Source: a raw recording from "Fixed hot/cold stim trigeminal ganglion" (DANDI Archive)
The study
Larval zebrafish are imaged by two-photon microscopy while flowing water is warmed and cooled in a fixed sequence. The trigeminal ganglion holds the somatosensory neurons of the head; the archive also names the lateral hypothalamus.

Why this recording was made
It is one of several planes from fish 42 (5 days old, nac -/-; Elavl3-H2B:GCaMP6s), each with its own run. Plane 5 is aimed at the trigeminal ganglion; neighbouring brain and ganglia may be in view, and nothing is labelled. Nuclear GCaMP6s brightens as calcium rises in neurons; 'vglut' in the file name may mean a second label. Single grey panel, 0-1073 s, 198 frames of 5.4 s (13 raw frames averaged, so brief events are blurred), 0.434 µm per pixel, fixed contrast. No motion or bleaching correction; sideways or depth shifts can mimic activity. Water: 24.5 °C at 0 s, 18.5 at 78 s, 25 at 104 s, 24 at 136 s, 30.8 at 171 s, 28.7 at 195 s, 33.8 at 224 s, about 32 from 252 to 320 s, about 18 from 414 to 498 s, about 25 from 545 to 627 s, about 32 from 661 to 734 s, 25 at 809 s, 24 at 869 s, about 18 from 924 to 971 s, 28.8 at 1020 s, 25.4 at 1053 s, 31.7 at 1073 s.

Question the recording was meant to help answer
How do these neurons respond to hot and cold stimuli?

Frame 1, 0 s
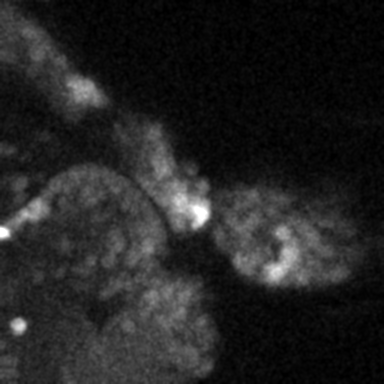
Somatosensory neurons of the trigeminal ganglion sit just outside the brain and send one branch to free endings in the skin of the head and another into the hindbrain. In zebrafish and other vertebrates, warming or cooling gates thermosensitive channels, including TRP family members, in such endings. The resulting spikes open calcium channels in the soma, calcium spreads into the nucleus, and H2B-GCaMP6s brightens with a lag and decays over seconds. Larvae use these signals to steer away from harmful temperatures. Warming and cooling the water in turn will test which neurons are driven by heat, by cold or by both, and whether they report absolute temperature or its change.

At 24.5 °C, before the first cooling, the tissue shows dense, mostly dim nuclei in what is probably brain, with separate cell clusters beside it. The compact cluster against the brain margin and the oval group beyond it are both candidate ganglia; which is trigeminal cannot be settled from one unlabelled plane. A few cells at the compact cluster's outer tip and along the oval's inner band are much brighter than their neighbours. They may hold high resting calcium, but strong expression or a second label would look the same, so only changes with temperature can show activity.

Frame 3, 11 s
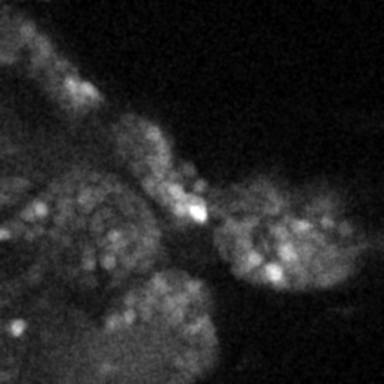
The neurons show no response here that can be tied to temperature; the optical section is probably moving to a different depth through the tissue. Within 11 s, before the water reaches its first cold point, the outlines of the brain lobes change and different nuclei appear in the brain and the oval group together. Calcium entry would brighten nuclei in place, without redrawing tissue borders, so a small movement of the larva or drift of the mount is the likelier cause.

The oval's bright inner band now resolves into separate round nuclei, as expected for a histone-bound sensor, and another appears beside them. Some may truly have gained calcium, but newly entering the plane would look the same. The cell or cells at the compact cluster's outer tip stay bright throughout, which fits strong expression or sustained calcium rather than a brief spike burst. The resting baseline should therefore be judged from later frames, once the plane holds steady.

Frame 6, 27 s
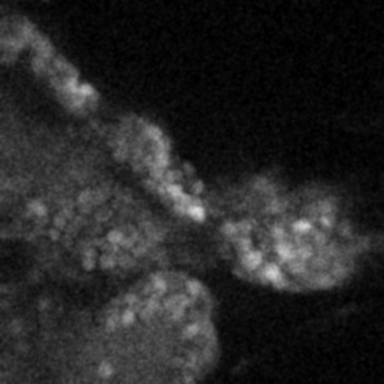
The tissue is still sliding through the optical section, so no heat or cold response can yet be assigned, even though the water may already have begun cooling toward 18.5 °C. Over 16 s the rounded border of the central brain lobe dissolves into diffuse tissue, while new nuclei sharpen within it. That gradual, one-way redrawing fits slow drift better than neurons firing.

Against this background, an isolated bright brain cell fades stepwise until it is almost lost. The tip cell of the compact cluster dims too, so its brightness is less constant than I suggested earlier. Decaying nuclear calcium could produce such slow fading, but so could nuclei leaving the plane.

In the oval group, the brightest inner-band nucleus dims as a more outward nucleus brightens and others become distinct. A mixed population could respond to cooling in opposite directions, but drift would produce the same exchange. A cold response would need nuclei that change while their neighbours and tissue borders stay fixed.

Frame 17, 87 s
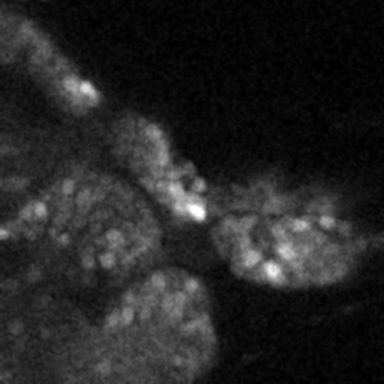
Cooling is probably driving the first believable neuronal responses, because from 27 to 76 s the tissue borders hold fairly steady while individual nuclei brighten in place. As the water falls toward 18.5 °C, a cell at the end of the upper strip climbs stepwise from 54 to 76 s and an outer nucleus of the oval group rises with it. Then, within one frame at 71 s, two nuclei in the dim tissue beside the oval flash together, just as a short row along the central brain lobe's lower edge, already rising at 65 s, peaks; no nucleus dims in exchange. The flash has largely gone by 87 s. Such selective gain fits calcium entry in cold-driven sensory neurons and their brain targets, though arousal as the water turns cold could also recruit them together.

By 87 s the lobe's rounded border has returned and new nuclei appear, so the section has shifted and the later fading cannot be read only as calcium decay. The compact cluster's tip cell, now brightest, was equally bright when this border showed at 0-11 s, so position may explain it. The border's return also corrects my earlier view of one-way drift: the movement is reversible.

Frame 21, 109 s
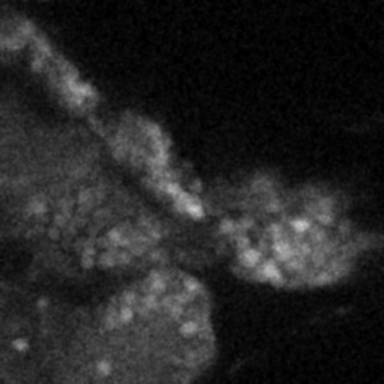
The neurons driven by cold could be falling quiet as the water rewarms from 18.5 to about 25 °C, but renewed movement through depth prevents a firm reading. The compact cluster's tip cell and the end cell of the upper strip both fade progressively over 22 s. That slow, shared decline is what nuclear calcium would do if cold-evoked spiking stopped. Over the same frames, however, the central brain lobe loses its rounded border again, a thin tissue bridge appears between strip and cluster, and isolated nuclei emerge deep in the lower brain, so fading cells may simply be leaving the plane.

The strip cell and the oval's outermost bright nucleus are already falling at 87-93 s, while the border is still at its clearest, which favours a true loss of activity in these two; the tip cell stays bright until the border itself goes. In the oval, one inner-band nucleus dims while a nucleus between it and the outermost one stays bright. A nucleus inside the lower lobe's outer margin brightens by 103 s, but only to the level it held before the plane moved, so its return to focus explains it better than a response to warming.

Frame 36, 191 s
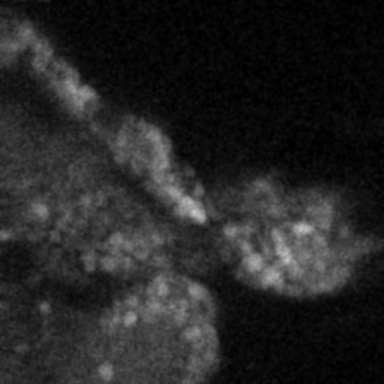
The first warming above baseline, to 30.8 °C at 171 s, may be recruiting a few sensory neurons in the oval group, but the group as a whole does not light up. As the water warms, nuclei near its centre gain contrast, and by 174 s one stands out as an elongated bright body, perhaps two touching nuclei, while the inner-band nuclei stay level or dim slightly. Heat-gated calcium entry in a small subset would look like this. However, the same nucleus was already fairly bright at 120 s, and the dark gaps beside it sharpen as the tissue shifts slightly, so a small depth change remains a real alternative.

The clearest event is in one neuron of the compact cluster, on the brain side of its wide end. Its nucleus flares at 180 s, just after the peak, is fading by 185 s and is back to its neighbours' level by 191 s, as after a single burst of spikes. One such burst cannot separate a delayed heat response from spontaneous firing.

An isolated deep-brain nucleus fluctuates, then is nearly lost after 153 s; inhibition by warmth or departure from the plane could explain that. The compact cluster's tip stays bright at both 25 and 30 °C, so its signal does not simply follow cold.

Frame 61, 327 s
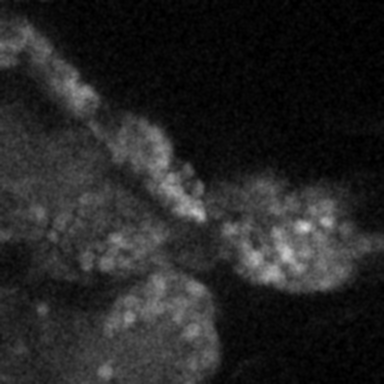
The strongest warming so far seems to recruit a few neurons at different moments rather than whole ganglia. In the oval group, a central nucleus brightens in place from 212 s, peaks at 229 s just after the 33.8 °C maximum and is back to its starting level by 245 s, before the warm hold. This strengthens the earlier hint of a warming-sensitive subset, and suggests that the cell needs rising or peak heat rather than sustained warmth.

One cell just behind the compact cluster's tip fires again and again: it is bright at 212-229 s, quiet at 234 s, bright at 245-251 s, strongest at 261 s and bright once more at 321 s. Repeated bursts between 31 and 34 °C could come from a warm-driven neuron firing intermittently. However, the 261 s flare is shared within one frame by a brain-facing cell of the same cluster and a cell in the oval's outer half, as a struggle or touch input might cause.

The oval's outer nucleus rises slowly from about 240 s and persists to 327 s; slowly regained firing is possible, as is a small depth shift. A brain nucleus brightens by 212 s but fades by 234 s, before the hold, so it does not track absolute heat.

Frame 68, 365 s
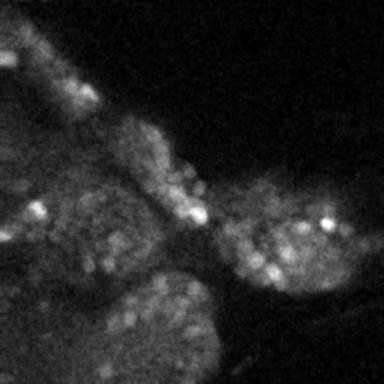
Cooling from the 32 °C hold is probably exciting a cold-driven subset of sensory neurons. The oval group's outer nucleus gains by 349 s and climbs steeply to 365 s, and the end cell of the upper strip rises over the same period. Both also brightened during the first cooling and faded on rewarming, so the repeat strengthens a cold response. They rise before the 18 °C hold, which suggests sensitivity to falling temperature or a threshold well above 18 °C.

The central lobe's rounded border returns from 354 s, as in the first cooling, so temperature may itself be shifting the plane. The outer nucleus starts to gain before that shift, which favours real firing. The compact cluster's tip cell jumps only with the shift, and it was as bright at the start of the recording, at 24 °C with the same border in view, so its brightening is probably a matter of depth. The bright brain nuclei appearing by 359 s stay ambiguous. The lobe's lower-edge row has not repeated its earlier rise, which for now weakens its cold label.

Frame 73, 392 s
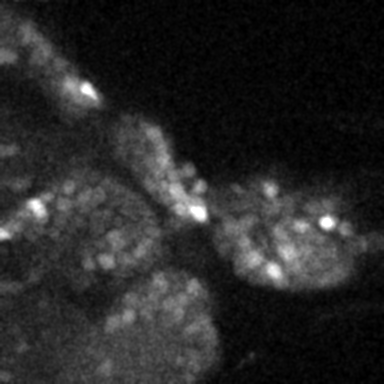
Cold-driven neurons are probably still being recruited as the water falls toward 18 °C, some early and some late. The end cell of the upper strip keeps climbing until about 381 s, then stays very bright, while the oval's outer nucleus holds the high signal it had already reached. Ongoing spiking could sustain this nuclear calcium, although slow H2B-GCaMP6s decay and averaging would hide pauses. The compact cluster's tip cell is bright too, but probably because of where the plane lies. In the dim fringe of the oval group, another nucleus emerges from about 381 s and is distinct by 392 s, as a cell with a lower temperature threshold might.

In the brain, a bright cell beside the central lobe peaks near 381 s and dims slightly by 392 s, and a nucleus close by flares from 381 to 387 s. They could be downstream neurons responding transiently to cooling, or part of an arousal response. The major borders stay fairly steady, but faint structures appearing deeper in the brain leave a small depth shift possible. The lobe's lower-edge row also gains by 381 s, so I discounted its cold response too early.

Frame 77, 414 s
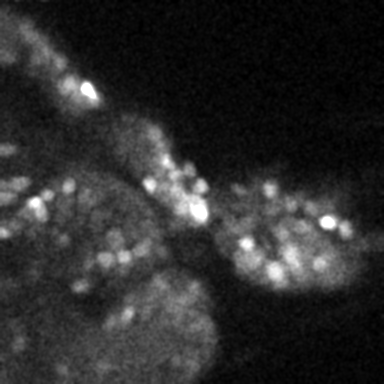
The cold-driven neurons appear to stay active as the water reaches 18 °C, and at 414 s a burst of activity sweeps through ganglion candidates and brain together. Until 409 s the upper strip's end cell and the oval's outer nucleus stay very bright, the oval's fringe nucleus climbs, and the central lobe's lower-edge row gains from about 398 s, strengthening its cold label. The compact cluster's tip cell is equally bright, but its brightness goes with the depth of the plane.

Within one frame, many nuclei then light up along the oval's inner band and in its outer half, on the brain-facing side of the compact cluster, farther back in the strip and around the central lobe. Almost none dims, and the tissue outlines stay put, whereas the depth shift at the start of the recording removed nuclei as well as adding them. Real firing is therefore likelier than movement, though the plane is still creeping. The burst comes just as the fast cooling ends at 18.4 °C, as the smaller flash did at 71 s near 19 °C, with the lower-edge row taking part in both. Cold may recruit these cells directly or trigger an escape attempt. The brain-facing cell and the oval's outer-half cell also flared together in warm water at 261 s, so for them arousal or struggle is likelier than cold.

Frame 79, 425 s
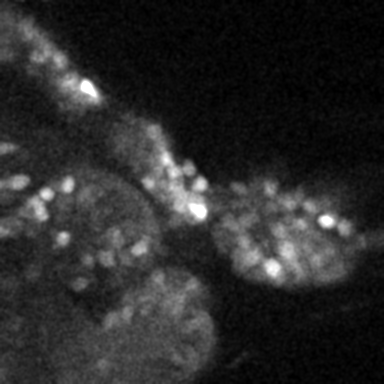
The neurons I took to be cold-driven probably keep firing into the 18 °C hold, while the burst that began at 414 s dies away within about 11-16 s. The end cell of the upper strip and the oval's outer nucleus stay very bright, although near-saturated signals could hide modest adaptation; the compact cluster's tip cell is bright as well, but less informative.

The recruited cells peak and fade on different schedules. The upper inner-band nucleus of the oval dims by 419 s, whereas the oval's outer-half nucleus, the compact cluster's brain-facing nucleus and cells farther back in the strip peak at 419 s and then drop. Tissue position changes little meanwhile, so a shared burst followed by calcium clearance, at rates set by how long each cell kept firing, explains this better than a shift of the plane. Cold onset, arousal or a struggle could have set it off; either way, these cells show no sustained cold response.

The oval's lower inner-band nucleus stays bright. In the central lobe, the lower-edge row dims as its outermost member brightens, and an isolated nucleus nearby peaks only at 425 s, so the brain cells are not driven as one group.

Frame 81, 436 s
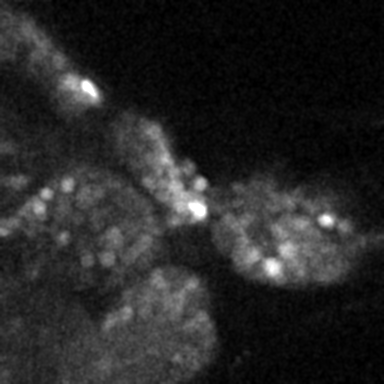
The small set of cold-driven candidates probably keeps firing through the 18 °C hold while activity around them subsides. The upper strip's end cell remains very bright, and the oval's outer nucleus loses only a little. This persistence fits tonic signalling of cold rather than of cooling alone, although near-saturated nuclei could conceal adaptation. The compact cluster's tip cell also stays bright, but its signal follows the depth of the plane too closely to count.

Nuclei in the oval's dim fringe, farther back in the strip and on the compact cluster's brain-facing side fade, mostly by 430 s. Neurons clearing calcium after the burst would do this, so any cold response in the fringe is transient.

In the central lobe, the row's outermost member drops by 430 s, whereas the isolated nucleus holds until then and dims by 436 s. Two nuclei on the lobe's deeper margin, however, dip together and recover within 11 s. Slow nuclear GCaMP6s makes a small local movement the likelier explanation for that, so the timing of the brain fading is less certain. The oval's lower inner-band nucleus stays bright, consistent with either sustained calcium or strong expression.

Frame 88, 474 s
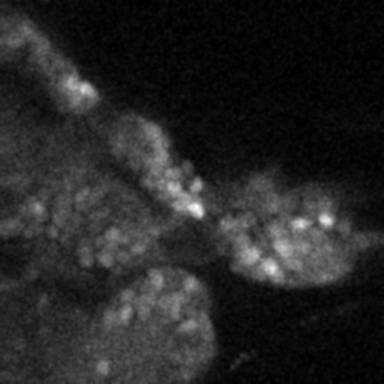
The cold-driven candidates may be starting to adapt during the steady 18 °C hold, but unequally. The upper strip's end cell falls progressively from about 447 s to roughly the level of its neighbour, while the compact cluster's tip cell weakens less and the oval's outer nucleus stays bright. Declining spike rates in some cold-sensing neurons, with slow calcium clearance, would produce this and would weaken my tonic-cold reading for the strip cell.

Movement through depth remains a strong alternative: the central lobe loses its rounded border from about 458 s, the bridge to the compact cluster reappears, and lower-lobe nuclei sharpen. The fading of the central lobe's lower-edge row is therefore not evidence of silencing. Because this shift occurs at constant temperature, the plane does not simply follow the water, though delayed relaxation could contribute.

In the oval, a nucleus beside the steady outer one brightens by 463 s and persists; late recruitment by cold is possible, but so is its entry into the plane.

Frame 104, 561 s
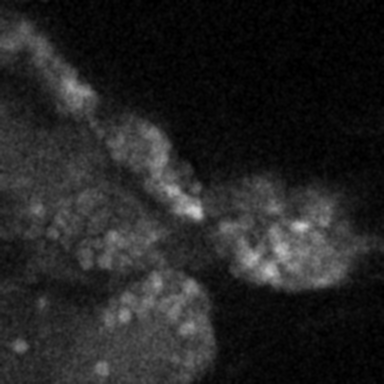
The oval group's outer neuron probably stops firing as its cold drive is removed, giving the clearest cold-off response so far. Its nucleus stays bright through the end of the 18 °C hold and at 501 s, weakens by 517 s as the water rewarms, and is almost lost by 534 s. Falling spike rate followed by slow nuclear calcium clearance would produce this. The adjacent nucleus stays bright in place, so the loss is selective, and its persistence at 25 °C weakens my suggestion that cold recruited it.

The compact cluster's tip cell dims only partly, while the small round cell beside it and the strip's end cell also fade.

Depth movement still limits this reading: the thin strip-to-cluster bridge returns, and an isolated deep-brain nucleus appears by 534 s. Both features also appeared during the first rewarming, so the nucleus could be warming-driven, but a temperature-linked shift of the plane is at least as likely.

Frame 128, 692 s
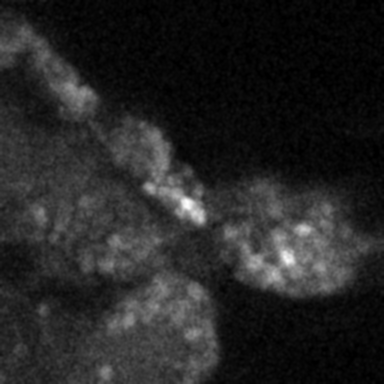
Warming to about 32 °C is probably exciting a small heat-driven subset of sensory neurons, with the best repeatability yet. Through the 25 °C hold and at 648 s, early in the warming, a central oval nucleus stays ordinary. From 659 s it flares in place beside unchanged neighbours and stays bright at 692 s, as calcium entry from heat-evoked spiking would do. A nucleus in this central region also gained during both earlier warmings, so the heat label strengthens.

Not every flare is thermal. At 577 s, with the water steady at 25 °C, a neuron on the outer side of the compact cluster's wide end flares strongly for one frame and is nearly gone by 583 s, so these cells can fire without any temperature change.

A cell just behind the cluster's tip flares only at 692 s, together with the brain-facing neighbour and, more weakly, a cell in the oval's outer half. The same three cells flared together at 261 s in the first 32 °C hold, and the latter two also joined the burst at 414 s in cold. A shared drive such as struggle or touch therefore fits better than a delayed heat response, although warmth may make the cell behind the tip more excitable.

The isolated deep-brain nucleus peaks at 626 s, at steady 25 °C, then fades almost completely during warming, so my suggestion that it is warming-driven looks wrong; inhibition or loss from the plane fits better.

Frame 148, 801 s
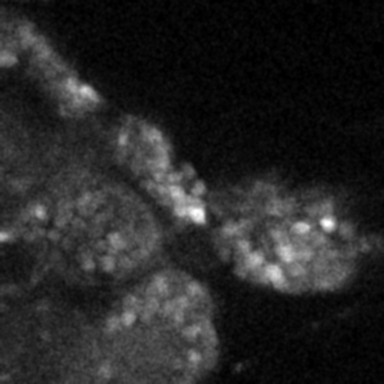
The cold-driven neurons are probably firing again as the water cools from 32 °C, giving a third repeat of this response. The oval group's outer nucleus already creeps up during the later part of the warm hold, from about 700 s, with the plane steady, then climbs faster from about 757 s to 801 s beside a steady neighbour; the strip's end cell follows from 779 s. Mammalian cold receptors fall silent on warming and resume firing as they adapt to the new temperature (PMC4591370), which could explain the early creep. At 801 s the water is still about 26 °C, yet the outer nucleus was almost lost near 24 °C during rewarming. These cells therefore probably signal falling temperature, or adapt to recent warmth, rather than following absolute cold alone.

The possible heat responses were brief: the pair near the compact cluster's tip and the central oval nucleus fall by 708 s, with the water still near 32 °C. The oval cell regains only a little. A neuron on the brain side of the compact cluster's wide end flares at 790-801 s; it also flared at 180 s in warm water, so it is not simply tuned to cold.

The central lobe's border returns by 784 s as the bridge disappears, as in earlier coolings. The compact cluster's tip cell brightens with it, so depth probably explains that gain.

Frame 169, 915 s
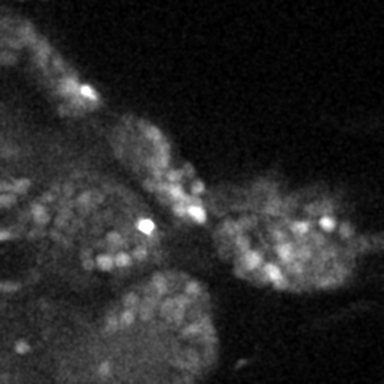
The oval group's outer neuron probably adapts when cooling pauses and fires again when it resumes, the strongest evidence yet that it reports falling temperature. Its nucleus does most of its fading from 817 to 855 s, while the water drifts only from 25 to 24 °C, is dimmest at 877 s, recovers by 893 s and is bright at 915 s on the way to 18 °C. The central lobe's border holds until about 855 s, so depth movement is a weak explanation for the main fade; it then softens until about 888 s, so the last of the dimming is less certain. The strip's end cell flares mainly by 915 s, as a cell needing colder water might; the compact cluster's tip cell changes less.

A neuron on the outer side of the compact cluster's wide end flares at 882-888 s and fades by 893 s. The same cell fired at 577 s at steady 25 °C, so this is probably spontaneous.

Cooling also probably recruits brain neurons. The lobe's lower-edge row brightens from 877 s, one nucleus after another, and a nucleus at its outer margin, absent at 877 s, appears at 882 s and is extremely bright by 910 s. They could be downstream cold-responsive or arousal-related cells. The outer-margin cell stayed dark through the two earlier coolings to 18 °C, so cold alone does not reliably drive it. The isolated deep-brain nucleus appearing at 915 s is ambiguous.

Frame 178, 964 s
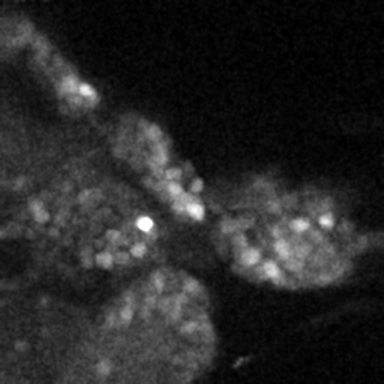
The cold response is splitting into sustained and transient parts as the water settles near 18 °C. The central lobe's outer-margin nucleus remains extremely bright to 964 s, as continued firing would allow, although saturation could hide a decline. The oval's outer nucleus weakens gradually from about 926 s and the strip's end cell after 953 s, but both stay above most neighbours. That fits partial adaptation once cooling stops; because the outer nucleus keeps some signal, and stayed bright through the earlier cold hold, my falling-temperature reading was too exclusive.

A burst again marks the end of the cooling ramp. From 921 to 937 s the lobe's lower-edge row, nuclei on the lobe's far side and small cells beside the compact cluster brighten together, with almost nothing dimming, and most fade by 959 s. The row and the far-side nuclei also brightened near the end of the two earlier coolings to 18 °C, so this is probably a repeatable, transient response to cold or to the arousal it causes. The oval's inner-band and outer-half cells that fired at 414 s stay quiet, so the burst is smaller this time.

The row peaks at 931 s, then its members diverge: the middle one dims most while the outermost stays brighter. The isolated deep-brain nucleus is weak at 926-931 s and returns by 948 s, and the lobe's border softens by 959 s, so depth movement may contribute to the later fading.

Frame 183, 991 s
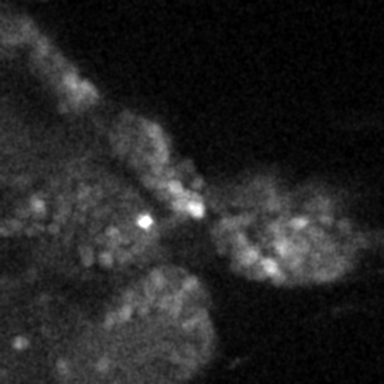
The oval group's outer neuron probably stops firing as rewarming from 18 °C removes its cold drive, repeating its earlier cold-off response. Its nucleus dims from about 975 s and is almost lost by 991 s, while the adjacent nucleus stays bright in place and the tissue keeps nearly the same depth, making this the cleanest cold-off yet. The strip's end cell fades over the same period, down to its neighbours' level, consistent with slow nuclear calcium clearance after spiking falls. The compact cluster's tip cell stays bright as the water warms, as expected if its signal depends on depth rather than temperature.

A cell of the compact cluster flares at 970-975 s, before or just as warming begins, and is back near its starting level by 980 s. It lies farther from the tip, by one to two nuclear diameters, than the cell that flared during the 32 °C holds, so it is a different neuron and says nothing about that cell's heat tuning. Spontaneous firing could explain it.

In the brain, the lobe's lower-edge row fades but its outer-margin nucleus stays very bright, through slow decay, continued firing or strong expression. The isolated deep nucleus brightens from 975 s and another emerges beside it by 986 s; because the plane moves little here, real activity in them is possible.

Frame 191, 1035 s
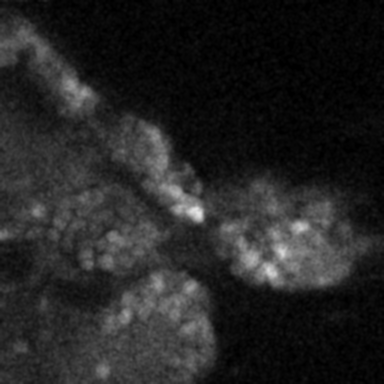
The central lobe's outer-margin neuron probably falls silent as warming removes its cold drive. Its nucleus stays extremely bright to 997 s, when the water is already near 26 °C, then fades stepwise from 1008 s and is lost among its neighbours by 1035 s. Nearby nuclei hold their positions, so slow nuclear calcium clearance fits better than loss from the plane, and strong fixed expression, which I had left open, is unlikely. Saturation may hide an earlier start to the decline.

Near the 28.8 °C peak, two other brain neurons flare together at 1019 s: one on the lobe's inner side and one close to its lower edge. The lower-edge cell is back to its neighbours' level by 1029 s, the other by 1035 s. Neither responded to any earlier cooling or warming, including the hotter ones, so spontaneous firing or arousal is likelier than heat. The lower-edge cell is not one of the row that brightened in cold, whose cold label therefore stands.

The isolated deep nucleus peaks at 997 s and fades by 1013 s, as in the previous warming, through inhibition or a plane shift. In the oval group, central nuclei gain only slightly by 1035 s, too little to confirm a heat response.

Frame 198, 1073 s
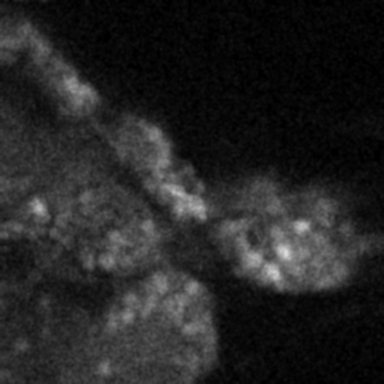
A central-lobe neuron fires as the water turns from cooling to rewarming at 25.4 °C, then falls quiet again. The nucleus on the lobe's outer margin is inconspicuous through 1051 s, while the water cools from 28.8 °C, becomes bright at 1057 s, peaks at 1062 s and is almost back to its neighbours' level by 1073 s, while nearby nuclei stay put. That isolated rise and fall suits a calcium transient. It is in the same place, to within a fraction of a nucleus, as the cell that stayed bright through the late 18 °C hold, so it is very probably the same neuron. Because it rises only around the temperature turn, the small cooling, the start of rewarming or spontaneous firing could each have triggered it. The upper strip's end cell and the oval's outer neuron show no clear response, so this cooling may be too small or too warm for them.

In the oval group, a central nucleus dims by 1040 s and regains from 1062 s as the water warms, as a heat-driven cell would. Inner-band nuclei change little and the plane shifts a little at the same time, so depth movement remains possible. A nucleus beside the central lobe brightens only by 1068-1073 s, a tentative warming response. The isolated deep-brain nucleus peaks near 1046 s and fades with warming, again fitting inhibition or a plane shift.

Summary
Somatosensory neurons convert temperature at skin endings into spikes, probably through TRP-type channels. Spike-evoked calcium reaches the nucleus, where H2B-GCaMP6s reports it with slow decay. Most nuclei did not follow temperature, and the clearest thermal responses were to cold. The oval group's outer neuron brightened during cooling (349-365 s), stayed bright through much of the 18 °C hold and was almost lost by 534 s on rewarming. It crept up again from about 700 s, was bright by 801 s, faded by 877 s at 23-24 °C, recovered by 915 s and was nearly lost by 991 s. The upper strip's end cell followed similarly. Near the end of each cooling to 18 °C (71-82, 414-425 and 921-937 s) a transient burst recruited brain nuclei around the central lobe, and at 414 s many ganglion cells too. Possible heat responses were sparse and brief; an oval central nucleus gained at 229 and 659-697 s. Several compact-cluster cells flared without regard to temperature. The plane shifts with temperature, and the compact cluster's tip cell, bright in most coolings, follows that shift.

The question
Partly answered. Cold probably excites a few neurons during falling temperature, with an adapting sustained component, and warming quiets them. The oval's outer nucleus shows this best: bright at 425, 801 and 915 s, lost at 534 and 991 s. Two changes occur while the tissue keeps nearly the same depth: the fade from 817 to 855 s as cooling pauses, and the loss from 980 to 997 s on rewarming. Depth movement alone is therefore unlikely. Heat responses are tentative; the oval's central nucleus is the best candidate. The cell behind the compact cluster's tip fired repeatedly in warm water, but its largest flares (261 and 692 s) were shared with other cells, so struggle or touch may drive them. The movie cannot confirm which cells are trigeminal, give thresholds or estimate the proportion of each type.

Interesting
1. *History dependence.* The oval's outer neuron was bright near 26 °C after cooling from 32 °C (801 s), yet almost lost near 24 °C after rewarming from 18 °C (534 s), and it crept up during both 32 °C holds. It may adapt its set point to recent temperature. In mice, cool-driven fibres adapt to the background and encode the size of a change (PMC7272120). Moderately sure; part of the gain at 801 s could still come from depth. Test with ramps of different rates and starting points, using volumetric imaging.

2. *An inconstant brain neuron.* An outer-margin cell of the central lobe was dark through the first two coolings to 18 °C, fired from 882 s, stayed bright through the late cold hold and faded by 1035 s. Very probably the same cell fired again at 1057-1062 s as the water turned from cooling to rewarming at 25.4 °C. Its excitability may have changed during the recording, through sensitisation or brain state. Fairly unsure; test with many repeated coolings and tail tracking.

3. *A burst as cooling ends.* At 414 s, nuclei in both ganglion candidates and around the central lobe brightened together, with almost none dimming, and mostly faded by 425-430 s. Smaller bursts came at 71-82 and 921-937 s, and neighbouring planes of the same fish, run separately, show bursts at the same phase of cooling. Real activity is likelier than movement. It could be a cold-onset response, or arousal or struggle triggered by cold; some members also flared together in warm water. Test with tail tracking and a calcium-insensitive nuclear label.

